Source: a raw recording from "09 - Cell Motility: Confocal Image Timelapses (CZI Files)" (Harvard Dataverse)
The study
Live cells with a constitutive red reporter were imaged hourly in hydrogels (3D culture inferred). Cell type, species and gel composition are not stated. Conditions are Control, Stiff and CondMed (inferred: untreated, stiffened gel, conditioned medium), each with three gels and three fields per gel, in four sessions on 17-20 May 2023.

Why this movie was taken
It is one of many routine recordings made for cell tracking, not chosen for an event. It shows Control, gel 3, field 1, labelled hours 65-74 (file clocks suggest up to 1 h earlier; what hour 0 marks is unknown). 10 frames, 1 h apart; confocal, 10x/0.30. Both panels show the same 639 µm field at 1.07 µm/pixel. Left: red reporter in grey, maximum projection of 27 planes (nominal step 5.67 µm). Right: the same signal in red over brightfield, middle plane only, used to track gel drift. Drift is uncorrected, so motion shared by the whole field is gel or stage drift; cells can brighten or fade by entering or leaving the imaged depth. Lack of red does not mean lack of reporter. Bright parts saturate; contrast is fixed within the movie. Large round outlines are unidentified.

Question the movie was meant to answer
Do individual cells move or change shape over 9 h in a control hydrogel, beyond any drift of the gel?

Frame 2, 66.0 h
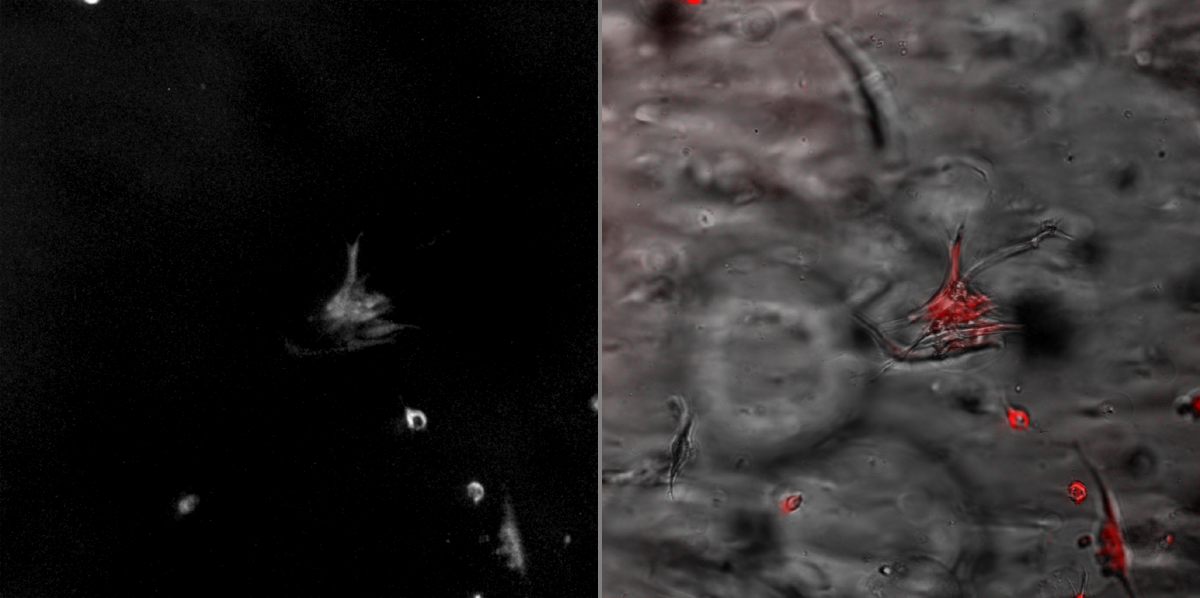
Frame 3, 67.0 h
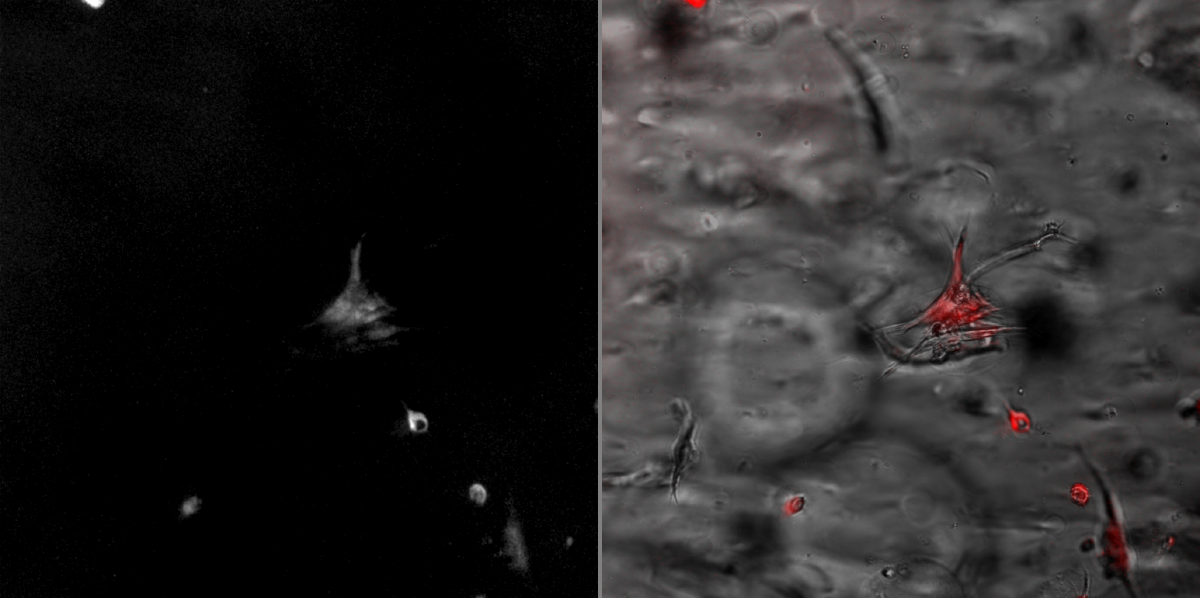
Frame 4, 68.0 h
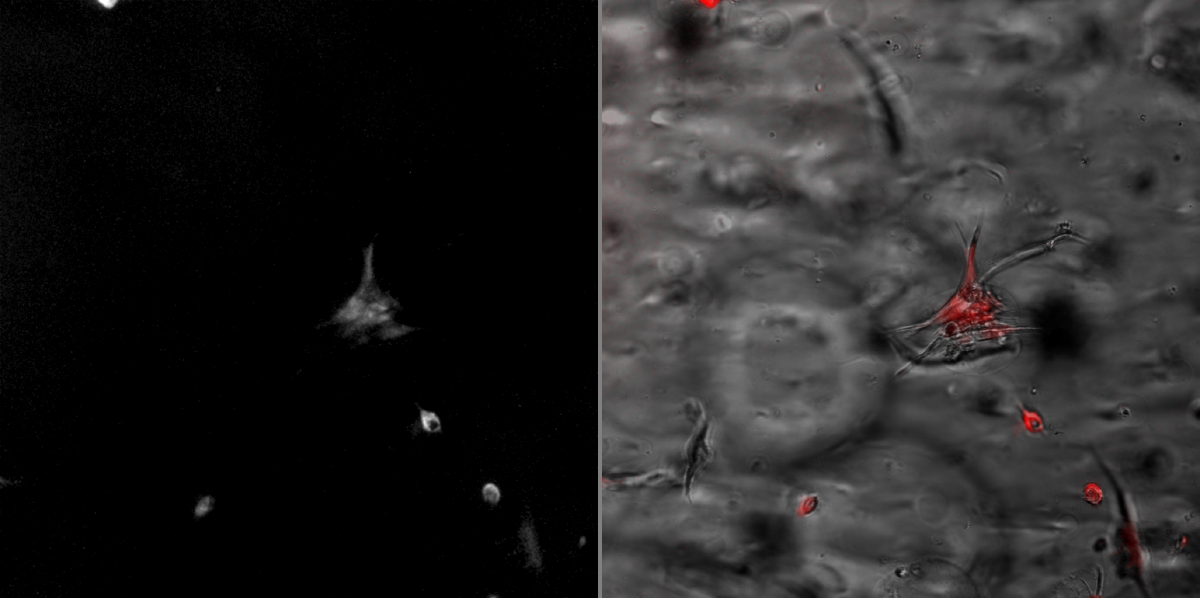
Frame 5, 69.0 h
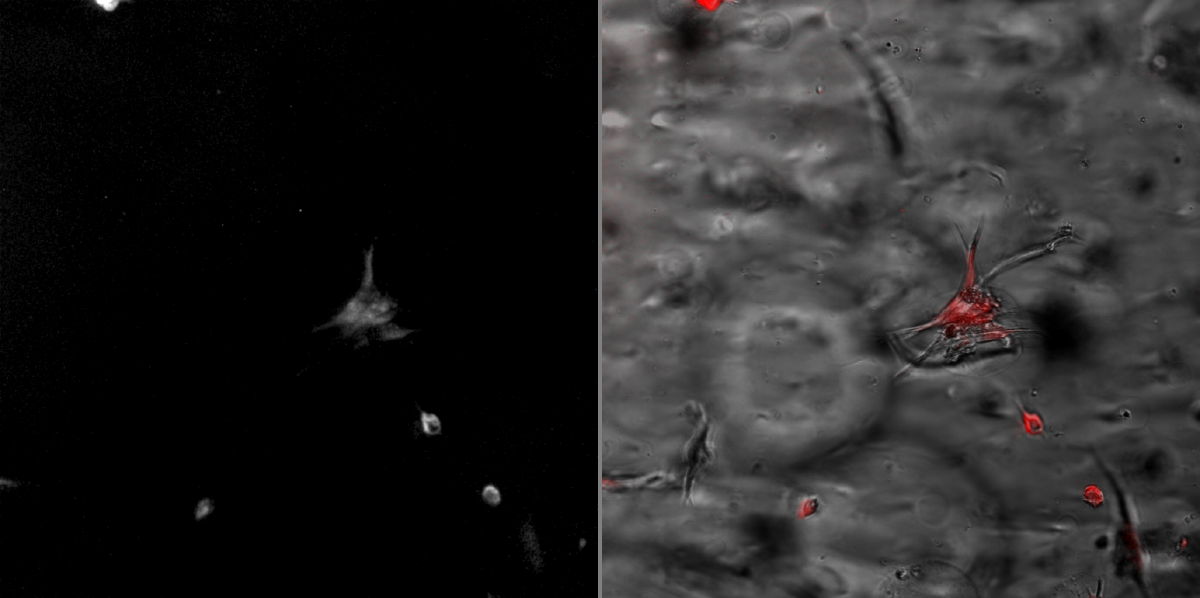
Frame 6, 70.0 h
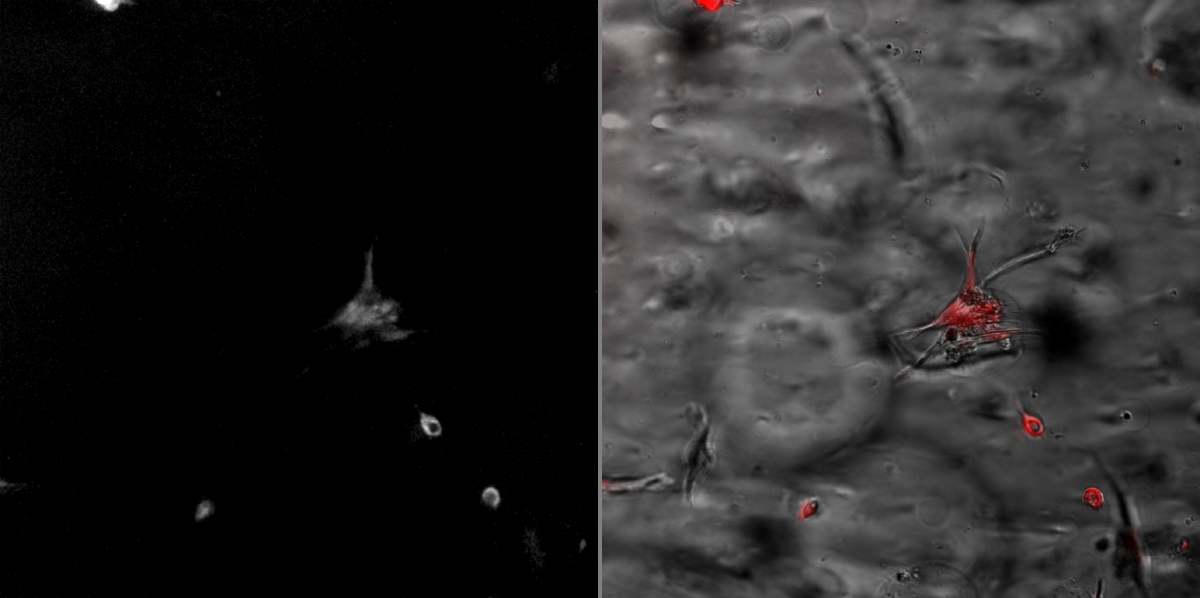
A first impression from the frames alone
Spindle cell loses its reporter over about 4 h while its body remains visible. Seen: reporter falls by about half or more each hour from 66 h, is almost gone by 70 h, and does not return when all compact cells rebrighten. The elongated outline stays visible, blurred, to 74 h. This questions the axial-drift explanation in my earlier notes. The reporter panel projects 27 planes at a nominal 5.67 µm, about 150 µm of depth, while the outline comes from the middle plane. A cell still seen as a recognisable shape there should probably not have left the whole stack. Inference: the cytoplasmic reporter leaked through a permeabilised membrane, was degraded or was quenched, leaving a cell husk held in the gel. A steeply tilted cell, an off-centre middle plane or a wrong step size could still rescue the drift explanation.

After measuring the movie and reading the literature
Fading cell probably drifted out of imaged depth
A long cell near the image edge loses its red signal over about five hours while its outline blurs, two small nearby objects fade with it and a cell elsewhere appears, so it most likely left the imaged depth rather than losing its label, though the raw depth planes that would prove this were not available.

The decisive test is missing: raw planes were not available, so nobody has watched this cell's red peak reach the end of the stack. What follows is the best inference.

Seen: one spindle-shaped cell, in one movie, holds its signal from 65 to 66 h and then loses about half per hour relative to two compact neighbours, with about 4% left at 70 h and no recovery. Its outline persists but blurs, sharpness falling from 0.66 to 0.45. A brightness dip shared by all five movies and a clipped display floor exaggerate the tail, but compact cells dipped by 14-30% at most.

The first reader inferred leakage through a damaged membrane. The wider field argues otherwise. Of 27 red peaks, five fade, three appear, sixteen persist and three are mixed. Two of the fading peaks are on the spindle; two are separate small objects about 29 and 67 µm away that reach zero by 69 h; one is on a process of the central cell. Meanwhile a cell at upper right, already visible in brightfield, rises from 1 to 176 units, and a left-edge process turns red as it sharpens. Objects leaving and entering over the same hours suggest movement or tilt in depth.

The objection that a visible outline cannot have left a 150 µm stack relies on the nominal step. In four of five movies red is concentrated in objects sharp in brightfield; the Stiff movie shows no such trend. A thinner effective depth is thus plausible but not measured. The record warns of focus drift and of depth differing between sessions.

Against this reading: nearby peaks persist, so objects must lie at different depths; some persisting peaks defocus without fading; the red spindle does not widen; a shadow test was inconclusive; focus and red correlate with either sign across objects. The small objects begin fading an hour earlier than the spindle and could be fragments of it. Steady halving also fits leakage.

In other movies, two of six tracked Stiff objects fade to about 2% and one enters; none of eleven tracked objects in the other three movies does so.

A maximum projection paired with a single brightfield plane can itself produce this appearance: red vanishes at the stack's edge while a blurred shadow remains. I put shared axial movement at about 90%, reporter loss at about 5% and the cell's own movement at about 4%. Focus drift is known (PMC5943362), as is fluorescent-protein loss from membrane-damaged cells (PMC6100089). Nothing biological is new; vanishing red here should not be scored as death without checking focus.

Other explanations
1. Membrane permeabilisation and leakage: about 4%. For: smooth halving per hour, thirds fade together, no recovery, outline persists, near neighbours persist. Against: steady defocus, separate objects lost over the same hours, opposite entries. Not disproved; no death dye or second label exists.
2. Degradation, silencing or quenching in this cell: about 1%. Same objections; untested.
3. Photobleaching: under 1%. Compact cells are at about 70-86% in frame 6 and above start by frame 8.
4. Field-wide dimming and clipped floor: contributes, not sufficient. A mid-session dip occurs in all 5 movies, worth 14-30% in the compact cells against 97% in the spindle.
5. The cell's own movement in depth: about 4%. Needs coincidence with the other objects' changes.

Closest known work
PMC5943362 (opened, passages read) is nearest to the favoured explanation: focus control compensating for 40 um of drift over 24 h. Same: focus loss from thermal drift and motion in depth. Differs: yeast brightfield, no fluorescent projection. PMC6100089 (opened, passages read) is nearest to the rival: GFP loss marks membrane-damaged cells by leakage and degradation, while apoptotic cells can retain it. Differs: toxin-treated A549 cells measured by plate and flow assays. Nothing biological is left as new; what remains is a caution for this dataset.

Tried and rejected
Shadow of the lost cell against background glow, frames 8-10: inconclusive; the left flank is equally dark and the upper spindle's dark band does not line up. Lateral widening of the red spindle: no trend (half-width 7-12 px), and it does not support defocus. Exponential shape as proof of leakage: rejected, since an axial tail with slowing drift can give it. Sharpness as a universal focus gauge: fails; correlations with red have either sign across tracked objects, and the red-by-sharpness trend is absent in Stiff. Corrected from my first draft: Stiff has two near-complete fades, not three; the fading small objects are not proven to be debris or "non-cell", and they do not fade exactly in step.

